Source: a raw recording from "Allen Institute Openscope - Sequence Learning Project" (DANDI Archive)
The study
Head-fixed mice on a running wheel passively watch three 2 s greyscale natural movie clips (A, B, C) while two-photon microscopy images four visual cortical areas at two depths each. Random-order sessions come before and after training sessions, in which A-B-C repeats for 50 min. The study asks whether cortical neurons come to predict a learned sequence.

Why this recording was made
It is one of many, not chosen for what it shows, and may be uneventful. It covers repeats 379-389 of 500, 38 min into a training session with no earlier one on record. Mouse 686381: male, 119 days, Cux2-CreERT2;Camk2a-tTA;Ai93(TITL-GCaMP6f). Anteromedial visual cortex (AM), 171 µm deep. GCaMP6f in upper-layer excitatory neurons brightens when a cell fires. Left: fluorescence. Right: same field as dF/F against each pixel's median in this clip, black 0% to white +48%. Lasts 59.32 s, 142 frames about 0.42 s apart, 1.2 µm pixels. Clips run back to back: A at -1.2 s, B 0.8, C 2.8, A 4.8, and so on. Running is fast in about 0-12 s, 21-27 s and after 57 s, otherwise near zero. Four raw frames are averaged per frame, with smoothing; motion was corrected by the authors; speckle is noise; steady fluorescence is hidden at right.
Question: which cells, if any, change brightness, when, and does this relate to the clips or to running?

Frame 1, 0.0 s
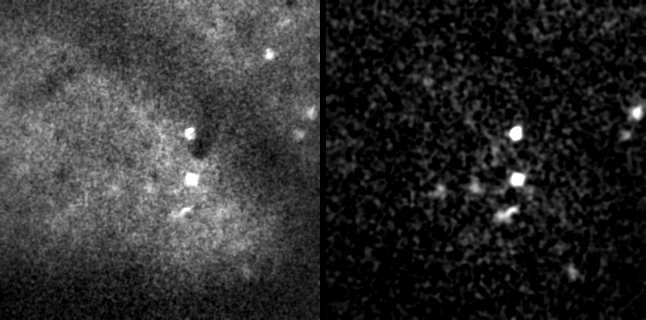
This is layer 2/3 of AM, a higher visual area, where excitatory neurons combine input from other visual areas with signals about locomotion and arousal. When one of these neurons spikes, calcium enters and GCaMP6f brightens within tens of milliseconds, then fades over several hundred, so each flash reports recent firing. Upper-layer neurons usually fire sparsely. The experiment asks whether, after hundreds of A-B-C repeats, some fire at a fixed point in the sequence or ahead of an expected clip. Running is the main confound: in AM it raises the activity of some neurons and lowers that of others (PMC8967903).

The mouse is now running fast, 1.2 s into clip A, and only a few cells are active. Two compact somata near the centre, beside a dark gap that is probably a blood vessel, are at or above the 48% dF/F ceiling. A short, slanted process below them, perhaps a dendrite, is also raised, as is a cell at one edge of the field with a weaker neighbour. Three fainter spots may be weakly active or out-of-focus cells. One bright soma in the fluorescence image has no dF/F signal, so it is at its usual level. Most of the neuropil is quiet. One frame cannot separate clip A from running as the cause.

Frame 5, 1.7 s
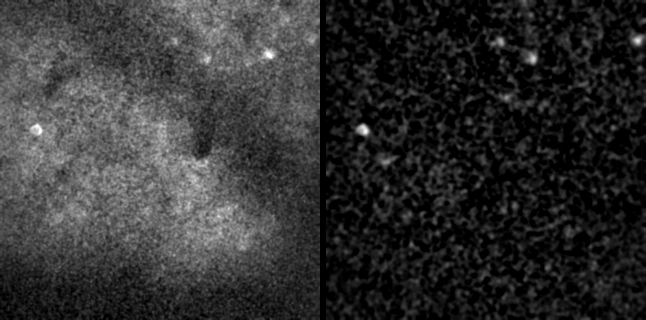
The active set of neurons turns over completely within 1.7 s, although the mouse runs fast throughout, so running alone does not explain which cells fire when. The two central somata dim by 0.4 s and are back to baseline or nearly so by 0.8 s, as expected when firing stops and calcium is cleared. The slanted process fades even sooner, which would suit a thin neurite. Two of the faint spots in the first frame prove to be active cells, since they flare at 0.4 s, late in clip A, then fade.

Clip B starts near 0.8 s, and no burst accompanies that switch: a cell cut off by the field edge and a few faint ones show around 0.8 s, and by 1.3 s the field is almost silent. By 1.7 s, 0.9 s into B, a different soma near the field edge fires strongly, with weaker cells across the dark band, probably a vessel's shadow. This succession could reflect changing movie content, but sparse spontaneous firing would look similar until it repeats.

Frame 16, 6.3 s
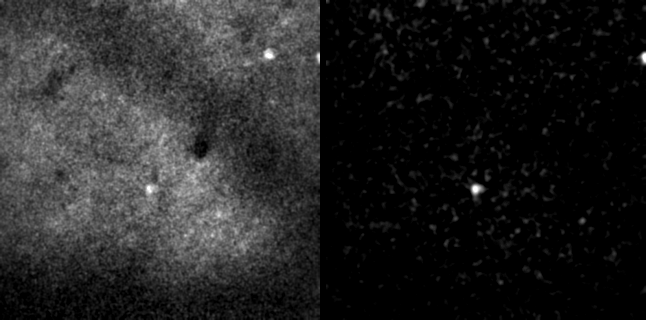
Neurons of AM keep firing in brief, sparse turns while running stays fast, with one or a few strongly active at a time. Late in clip B (2.5 s), one of the weak cells across the dark band is near its peak, along with a soma near the opposite edge, close to but distinct from the one active at 1.7 s. Both are quiet 0.6 s into C, when a neighbour of the first and a cell at the margin flash. Another soma is rising by 4.2 s and peaks at 4.6 s, just before C ends. At 5.0 s, as A begins, a second margin cell fires with a weaker soma on the far side of the field; a different soma follows at 5.5 s.

The soma below the gap fires from 5.9 to 6.7 s. It is the same cell that flared at 0.4 s, again in the second half of A, so it gives the first repeated clip phase. The pair beside the gap does not return with it.

The cell cut off by the field edge is bright late in C, dark at 5.5 s and bright again from mid-A, so it is not tied to one clip; the tissue moves sideways by less than 1 µm, so this is probably firing. The late-C soma could signal clip content or anticipation of A, but one firing cannot tell.

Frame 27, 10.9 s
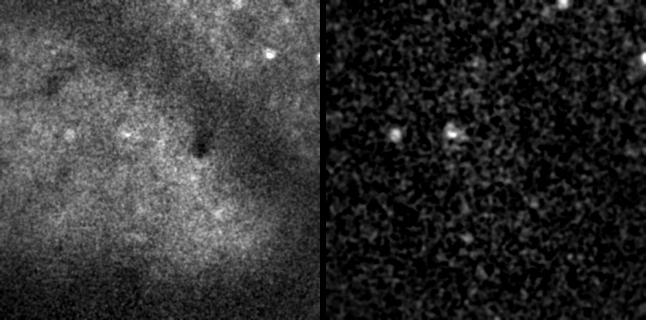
The AM neurons repeat an ordered series of firing that follows the movies. Late in clip B, a soma across the dark band fires strongly (8.0 and 8.4 s) along with one near the opposite edge. By 0.5 s into C, the first has given way to a close neighbour, and a cell at the margin is bright at 9.7-10.1 s. These are the same sites, order and clip phases as at 2.5-3.8 s, although the opposite-edge soma is still fading in C this time. With running fast on both passes, a clip-locked drive becomes more likely than chance, but two passes are few.

The soma below the gap is silent by 7.2 s. The edge-cut cell stays bright into early B, is gone by 7.6-8.0 s, and returns late in C, as before. The late-C soma seen at 4.6 s fires again, peaking at 10.5 s and already declining at 10.9 s. At 10.9 s a second soma joins it and the second margin cell fires, as it did at the previous A onset. Clip A is only about 0.1 s old and each frame averages 0.4 s, so firing just before and just after the switch cannot be separated here. Visual response and anticipation of A remain indistinguishable from these passes.

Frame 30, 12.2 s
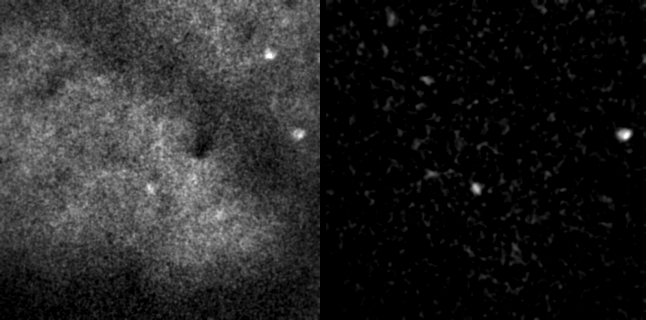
The late-C activity in AM shuts off just after A begins, and by mid-A other neurons have taken over. The two somata lit at 10.9 s fall within 0.4 s, both to baseline or a faint trace. The edge-cut cell also goes dark, as it did early in the previous A. The field is nearly silent at 11.4 s, with only the margin cell clearly raised, so the early-A firing seen at 5.5 s has no strong counterpart here.

By 11.8 s a soma across the dark band and the one below the gap start to brighten, and both are stronger at 12.2 s, 1.4 s into A. The second is at the site active at 0.4 and 6.3 s, so it has now fired in the second half of A on three passes in a row, although more weakly this time, as running ends. That favours clip-locked drive whose strength may depend on running. The cell across the band was barely active during the earlier passes, so its onset goes with the end of running as much as with A.

The diffuse signal also drops after 10.9 s, but such changes are almost as large in the dark vessel and dim margin as in bright tissue, so they are probably stray screen light, not neuropil.

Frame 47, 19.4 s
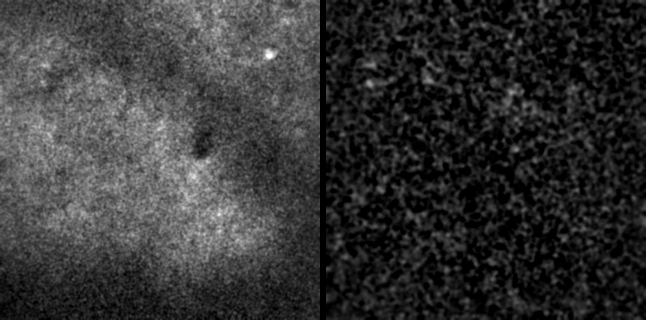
AM neurons keep firing sparsely after the mouse stops running, so locomotion is not required, but only some keep their clip timing. A soma near the opposite edge fires strongly 0.7 s into B (13.5 s), and by 13.9-14.3 s a second one takes over at the site active at 1.7-2.1 s, again in mid-B. So this mid-B cell follows the clip with or without running. At 17.2 s, 0.4 s into A, the second margin cell and the soma on the far side fire as they did at 5.0 s, another timing that survives at rest.

Other cells change. The soma below the gap is silent by 13.5 s and does not fire at 18.1 s, almost the same point in A as 12.2 s, and the late-B cell across the band is silent, so running or arousal had probably boosted them. The edge-cut cell is also silent late in C. The cell across the band that began at 11.8 s is faint at 14.7 s, moderate at 15.1 s, silent mid-C and strong at 16.8 s, so it does not follow one clip. Another cell there fires at 16.0 s, mid-C. By 19.4 s, 0.6 s into B, only faint spots are raised. The diffuse rises at 13.5, 16.8 and 19.4 s fit stray screen light.

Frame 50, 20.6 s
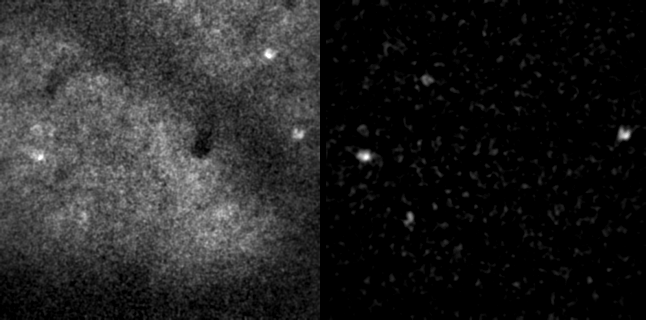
AM neurons hand over from one set to another during clip B while the mouse is still at rest. A soma near one edge goes from a faint trace at 19.4 s to the dF/F ceiling at 19.8 s, 1.0 s into B, then decays through 20.2 s and is dark by 20.6 s, as expected after a short burst. It is the cell that fired at 13.5 s, in the previous B. The mid-B cell active at 1.7 and 14.3 s is the weaker one raised at 19.8 and 20.2 s. By 20.6 s, 1.8 s into B, its close neighbour fires strongly, together with a cell across the dark band.

That neighbour is the late-B cell of 2.5 and 8.0-8.4 s, so its clip timing holds without fast running, although rising arousal could contribute before the mouse sets off around 21 s. Its partner differs, however. The earlier partner across the band shows only a faint trace at 20.2 s, and the cell lit at 20.6 s is the one that fired at 12.2 and 16.8 s in other clips. The pairing is therefore new, and the two late-B cells depend differently on running.

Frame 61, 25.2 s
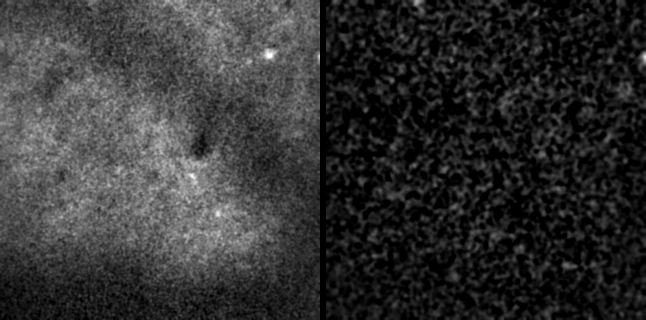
The AM neurons run through a mid-C to late-A series as the mouse runs again. The late-B cells are at or near baseline by 21.5 s. At 21.9 s, 1.1 s into C, several cells fire together: a soma beside the steadily bright cell that was also active in mid-C at 16.0 s, the first margin cell, another near the band, and the soma that fired at 19.8 s in B, which therefore is not selective for B. The late-C soma rises at 22.3 s and reaches the ceiling at 22.7 s, just before A. The far-side soma fires 0.3 s into A, another at 23.6 s, and the one below the gap at 24.0-24.4 s.

From late C onward the sites and phases match 4.2-6.7 s, so clip drive is favoured. The late-C soma and the cell below the gap were quiet at rest one pass earlier, so running or arousal probably boosts them. The early-C neighbour across the band is only faint at 21.5 s, as running begins. The late-C soma could still signal content or anticipation.

The edge-cut cell, silent at rest, returns late in C and again from mid-A to early B; sideways movement is under 1 µm, so running-dependent firing is likely. By 25.2 s somatic firing is minimal, and the diffuse rise is probably stray screen light.

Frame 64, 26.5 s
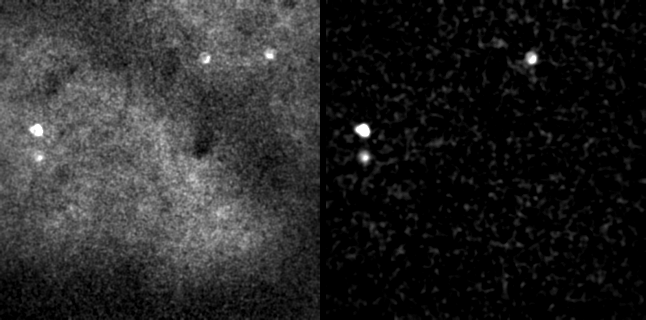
AM neurons again recruit a small group in the second half of clip B, and this time the order of firing is visible. The late-B cell across the dark band is already strong at 25.7 s, 0.9 s into B, reaches the dF/F ceiling at 26.1 s and is fading by 26.5 s. The mid-B and late-B somata near the opposite edge, barely raised at 25.7 s, brighten by 26.1 s. The mid-B one is still at the ceiling 1.7 s into B, so its firing probably continued or was more intense.

These are the sites active in B at 1.7-2.9 s, and two of the three fired at 8.0-8.8 s. Running stays fast throughout, so it does not explain this timing within B, and clip-locked drive gains support. Running may instead set the strength: the cell across the band fired fully in this and both earlier running passes, but was silent or faint in the two B passes at rest.

The edge-cut cell is essentially gone by 25.7 s, resembling its loss during B by 8.0 s. The diffuse signal falls by 26.5 s, again probably stray screen light.

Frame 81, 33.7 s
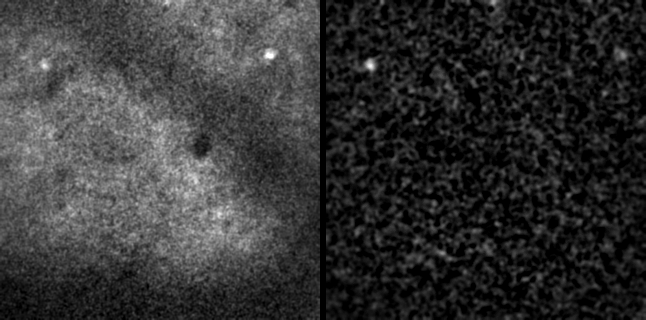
AM neurons quieten as the mouse comes to rest, but the mid-B response persists. The late-B group is dark by 27.8 s, 1.0 s into C, when the first margin cell fires, as in mid-C on every earlier running pass. In the next B, the mid-B soma fires strongly at 31.6-32.0 s and is already fading at 32.4 s; the cell that fired at 13.5 and 19.8 s joins more weakly. The late-B cell across the band reaches only a faint level at 32.0-32.4 s. So, at rest, drive to the mid-B soma holds while that cell's response shrinks, which suggests that running or arousal scales some cells more than others.

The cell across the band that first fired at 12 s, weakly raised at 27.8-29.0 s, reaches the dF/F ceiling at 30.3 s, 1.5 s into A, and fades through 31.1 s. It has fired mostly at rest, so strong firing needs no locomotion.

The soma of 13.5 and 19.8 s brightens again at 33.7 s, 0.9 s into C. It also fired near that phase at 21.9 s but not at 27.8 s, so it has a second, unreliable response in C. The higher diffuse signal at 33.7 s is probably stray screen light.

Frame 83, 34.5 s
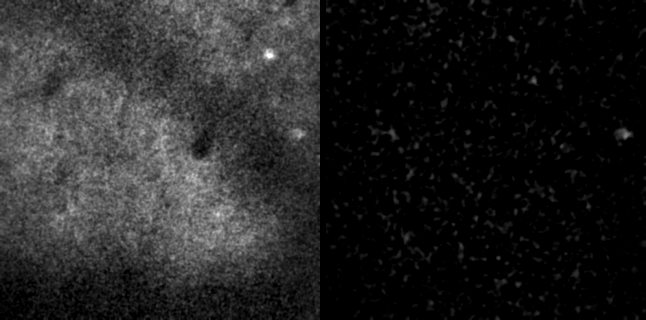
AM neurons pass activity quickly from one cell to another through the second half of clip C, with the mouse at rest, so this sequence is not driven by running. The isolated soma that was bright at 33.7 s is at baseline by 34.1 s, 1.3 s into C. Meanwhile the soma beside the steadily bright cell across the dark band, faint at 33.7 s, fires clearly, with a weaker neighbour. It also fired in mid-C at 16.0 and 21.9 s and weakly at 28.2 s, so this is its fourth consecutive C pass, which makes clip-locked drive likely with or without running. Both are dark by 34.5 s, when the cell across the band that fired at 30.3 s is moderately raised, 0.3 s before A.

These single-frame flashes suggest brief bursts followed by calcium clearance. The last cell is not the late-C soma of the running passes, which stays silent here, and its earlier firing in other clips argues against a specific late-C or anticipatory signal.

The diffuse signal collapses after 33.7 s, probably because stray screen light dims; the gap looks darker for the same reason, so no focal shift is needed.

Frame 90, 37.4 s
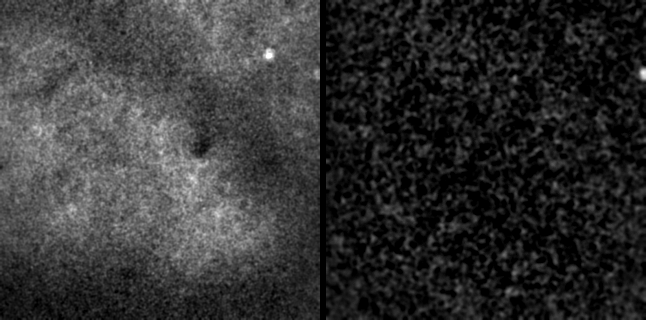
AM neurons keep firing in brief, sparse turns at rest as C gives way to A and then B. The cell across the band that was raised late in C hits the dF/F ceiling at 34.9 s, dims at 35.3 s, then is at the ceiling again at 35.8-36.2 s before fading. It probably fired two bursts; since it has fired at many clip phases, mostly at rest, anticipation of A is an unlikely explanation. The far-side soma peaks at 35.3 s, 0.5 s into A, and is dark by 36.2 s. It also fired early in A at 5.0, 17.2 and 23.1 s, running or not, so it appears to respond to the start of A.

A cell at the field edge is faint at 36.6 s, at the ceiling 0.2 s into B, and fading by 37.4 s. It lies about 19 µm from the edge-cut cell of the running passes and is a different neuron, not seen firing before. The original edge-cut cell is silent late in C and late in A, as it has been whenever the mouse rests.

The diffuse rises at 34.9 and 37.4 s, which brighten the dark gap too, are probably stray screen light.

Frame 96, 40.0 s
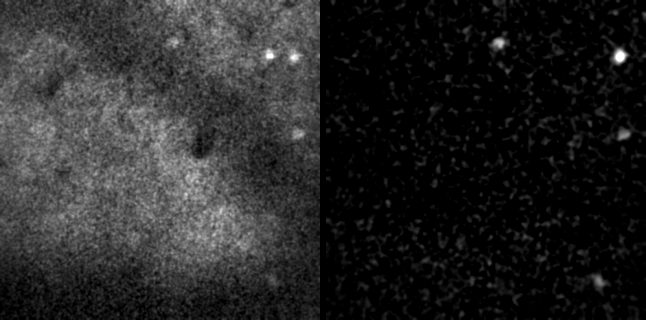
AM neurons replay a B-to-C firing order closely resembling earlier passes, while the mouse is at rest. The mid-B soma brightens 1.1 s into B (37.9 s) and fades by 38.3 s. By 38.7 s, just before C, its close neighbour, the late-B soma, takes over, together with the multi-burst cell across the dark band. The same two edge cells fired in this order at 1.7-2.5 s, and at 20.2-20.6 s with the first one weak; running began soon after that last pass and does not here. This strengthens clip-locked drive and weakens the idea that the late-B soma needs locomotor arousal. The late-B cell across the band, strong in every running pass, stays near baseline.

In C, the soma beside the steadily bright cell rises at 39.5 s and reaches the dF/F ceiling at 40.0 s, 1.2 s into the clip, its fifth C pass in a row, so it is probably driven by mid-C content. Another soma near the band and a faint spot toward the dim margin are also raised. The early-C neighbour across the band is only weak at 39.5 s, far below its level while running. The multi-burst cell brightens again.

The edge cell of 37.0 s is gone by 37.9 s.

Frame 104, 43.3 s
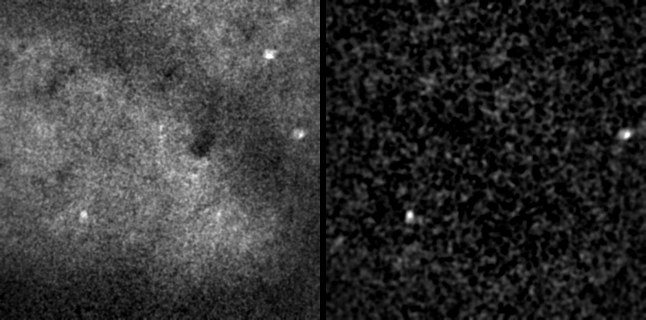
AM neurons continue their sparse handovers from C through A into B, with the mouse at rest. The mid-C soma and the one near the band fade by 40.4 s and are at or near baseline by 41.2 s. The far-side soma then fires 0.4 s into A, as it did early in A at 17.2, 23.1 and 35.3 s, so it is among the most reliably clip-locked cells and needs no running. A different soma fires at 0.9 s. At 42.1 s, 1.3 s into A, the one below the gap is moderately raised. It fired at this phase at 6.3, 12.2 and 24.0 s and was silent in two rest passes, so mid-A drive persists without running, but more weakly and less reliably.

The multi-burst cell across the dark band, near the field edge, behaves differently. It peaks at 40.4, 41.7 and 43.3 s, in C, A and B, with dimming between, so it fires repeated bursts not tied to one clip.

The field is nearly silent 0.1 s into B, without the edge cell's firing of the previous B. By 43.3 s another soma fires. The diffuse rise 0.5 s into B also fills the dark gap, so stray screen light is likelier than neuropil.

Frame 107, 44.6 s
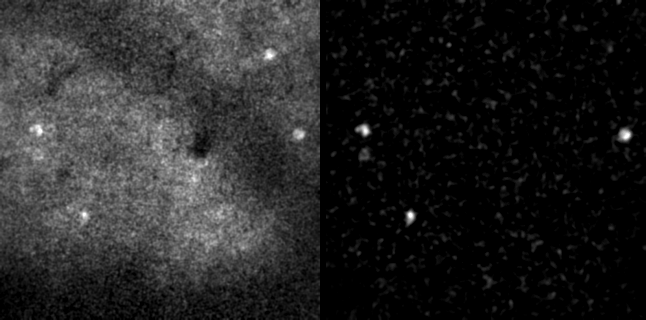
AM neurons replay the mid-B firing once more, with the mouse still at rest, though the late-B part is weak. The mid-B soma is silent at 43.3 s, reaches the dF/F ceiling 1.0 s into B and stays there at 1.4 s. It is dimming by 1.8 s, when its close neighbour, the late-B soma, is only faintly raised. The mid-B soma has now fired at this phase in most B passes (1.7, 14.3, 26.1, 32.0 and 37.9 s; weakly at 20.2 s), at rest and in running, so clip-locked drive is likely. The neighbour's weak response shows variable strength from pass to pass.

The multi-burst cell across the band dims at 43.8-44.2 s and brightens again by 44.6 s, late in B, but its earlier peaks in C and A mean it is not selective for B. A soma close to the mid-C one, beside the steadily bright cell, flashes only at 44.2 s. Another soma stays bright throughout, so it probably fired repeatedly.

The diffuse signal falls sharply by 44.6 s, as does the brightness of the dark gap, so the stray screen light probably dropped.

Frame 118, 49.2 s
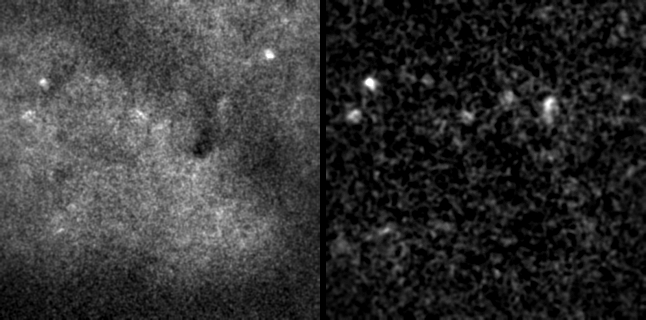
The AM neurons stay nearly silent through C and A, then several become active together early in B, with the mouse at rest throughout. The late-B cells are dark by 45.4 s, 0.6 s into C; the mid-C soma and the first margin cell are only weakly raised at 45.9 s, and the multi-burst cell at 46.3 s. The far-side early-A soma fires again 0.3 s into A (47.1 s) and is nearly gone by 47.5 s, as expected after a brief burst. Its response holds even in this quiet stretch. A different soma is weakly active at 48.4 s, 1.6 s into A, near its phase at 0.4 and 42.5 s, but the one below the gap is not, so its mid-A drive is unreliable at rest.

At 49.2 s, 0.4 s into B, two somata near one edge and several weaker spots brighten. An elongated patch in the dark band beside the gap also lights for this one frame, perhaps a neurite or a cell dimmed by the vessel's shadow; no sideways tissue movement accompanies it. The diffuse rise at this phase is probably stray screen light. The edge cell of 37.0 s is again absent early in B.

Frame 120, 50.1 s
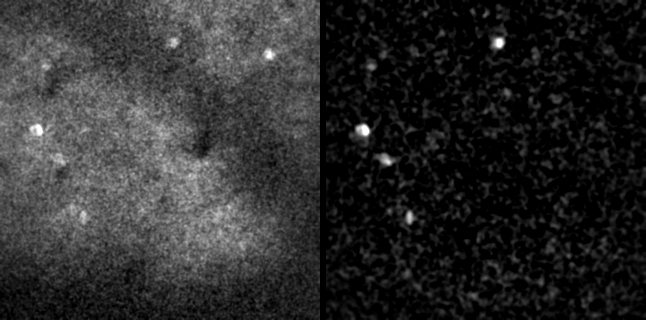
AM neurons change over again in early to mid B while the mouse rests, with most of the active group replaced within 0.4 s. Of the two early-B somata, the weaker is at baseline by 49.6 s and the brighter is much dimmer, then gone by 50.1 s. Meanwhile the mid-B soma brightens as a ring, as expected for cytosolic GCaMP6f around a dark nucleus, and reaches the dF/F ceiling 1.3 s into B. A neighbour rises with it, and the soma farther off that fired through 43.3-44.6 s is also raised.

The mid-B soma fired at the same place and phase at 32.0, 37.9 and 43.8 s, so this is its fourth B in a row at rest, and clip-locked drive is again favoured over running. A cell near the dark band is already at the ceiling 0.8 s into B and still bright at 50.1 s. It is the one raised with the mid-C soma at 40.0 s, and neither the late-B cell across the band nor the multi-burst cell, both of which are silent.

The patch beside the gap and the diffuse signal fade. The diffuse change is probably stray screen light.

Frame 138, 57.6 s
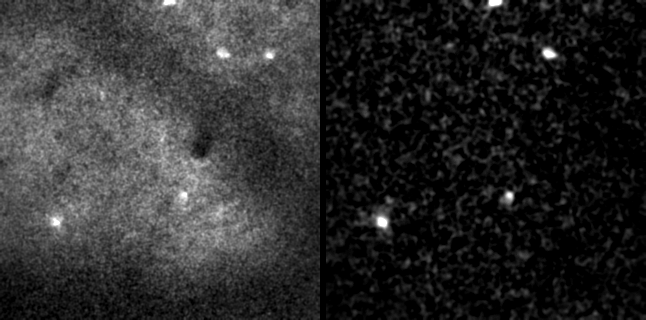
AM neurons repeat their mid-to-late-B firing at rest, and an early-C group then becomes active as running resumes. The group active at 50.1 s has stopped by 51.3 s, and C and A pass almost silently. Two familiar cells respond weakly, though: the first margin cell 0.9 s into C (51.7 s) and the far-side soma early in A (53.0 s). In B, the soma farther off fires at 55.5 s and the mid-B soma at 56.0 s; both are decaying by 56.4 s. At 56.8 s, just before C, the late-B soma takes over with a weak rise of the multi-burst cell, as at 38.7 s. The handover therefore recurs at rest, which favours clip-locked drive.

At 57.2 s, 0.4 s into C, the early-C cell across the band reaches the ceiling, and by 57.6 s the first margin cell and two somata on the near side have joined. The early-C cell is on the other side of the steadily bright cell from the mid-C soma, and it fired fully at this phase at 3.4 and 9.3 s, in the first run, but weakly in every pass since. Running or arousal therefore probably scales its clip response. The margin cell also returns to full strength.

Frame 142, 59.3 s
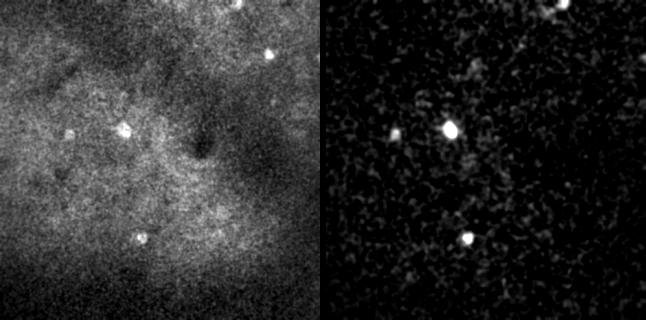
AM neurons carry out another late-C to early-A handover as the mouse runs fast. The cells active at 57.6 s fade at different rates. The early-C cell is at or near baseline 1.3 s into C, while the margin cell lasts longest. The late-C soma rises to the dF/F ceiling by 58.5 s, 0.3 s before A, then dims by 59.3 s. It fired fully at this site and phase at 4.6, 10.5 and 22.7 s, always in running, and at half strength or less at rest. In a random-order session of this mouse a day earlier, the cell at the same site fired late in C whichever clip followed, so C content is a better explanation than anticipation of A.

The edge-cut cell returns late in C and is nearly gone 0.5 s into A. It did this in every running pass and never late in C at rest, and the tissue moved sideways by less than 1 µm, so locomotor gain is likely. Two somata brighten about 0.1 s into A and strengthen by 59.3 s: the reliable early-A soma, and one that fired strongly at A onset only in running, at 10.9 s. The second margin cell joins them.

Across the clip, many cells keep fixed clip phases, running strengthens some of them several-fold, and learned prediction is not demonstrated.

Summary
AM layer 2/3 excitatory neurons combine visual input with running and arousal signals. GCaMP6f brightens as calcium enters during firing, then fades over several hundred milliseconds. Throughout, firing was sparse: a few somata flashed and were mostly replaced within about a second, while most cells stayed quiet.

The succession largely repeats every 6 s. A far-side soma and a margin cell fire early in A; a soma below the gap in the second half of A; a soma near one edge in mid-B; its close neighbour and a cell across the dark band late in B; another cell across the band early in C; a margin cell and a soma beside the steadily bright cell in mid-C; and another soma late in C. During the first run (to about 12 s) most of this series was strong. At rest it thinned, with near silence at 51-54 s, but the early-A, mid-B and mid-C responses continued. Several missing members returned in the second run (21-27 s) and the third (after 57 s).

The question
Largely answered. The mid-B soma fired about 0.8-1.7 s into B in 9 of 10 passes, including six at rest (it was weak at 20.2 s and missed the B at 6.8 s). A different soma fired at 13.5 and 19.8 s. The early-A soma was clear in 8 of 10 A passes. The mid-C soma fired in six consecutive C passes from 16.0 to 45.9 s, weakly in two.

Running is not required but strengthens some responses. The late-C soma reached the 48% ceiling or close to it in all four running passes (4.6, 10.5, 22.7, 58.5 s) and at most about 22% at rest. The early-C cell did so at 3.4, 9.3 and 57.2 s, and reached at most about 20% in other passes. The edge-cut cell fired late in C only when the mouse ran. One cell across the band behaves oppositely, firing in A, B and C mostly at rest. In AM, running affects single neurons in both directions (PMC8967903) and improves visual speed tuning (PMC12796763).

Much of this is visual response rather than learned prediction. In a random-order session of the same field a day earlier, before any recorded training, the site of the mid-B soma fired 0.9-1.5 s into all nine B clips whatever came before, and the late-C site fired whether A, B, C or grey followed. Matching cells by position is likely right but not certain, and smaller effects of training could still exist.

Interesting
1. One soma stays bright throughout, with dF/F near baseline apart from a brief rise to about 19% at 58.9 s, during running. It may be tonically active, express much indicator or be unhealthy; the median-based dF/F hides steady firing. I am sure of the brightness, not the cause. Test: targeted electrical recording, or checking whether its nucleus is filled with indicator.

2. Diffuse signal follows the clips very regularly, as a visual neuropil response would. But it rises almost as much in the dark vessel gap and dim margin as in bright tissue, whereas a change in indicator fluorescence should scale with brightness. Stray light from the movie screen is therefore the likelier cause, with moderate to good confidence, and it also explains why the gap seems to change shape. Test: replay the clips with the laser off.

3. The two central somata and the process lit together at 0.0 s and never again in this clip. They could share a transient input, or coincide by chance; confidence is low. Test: measure their correlation across the whole session, and trace the process in a z-stack.

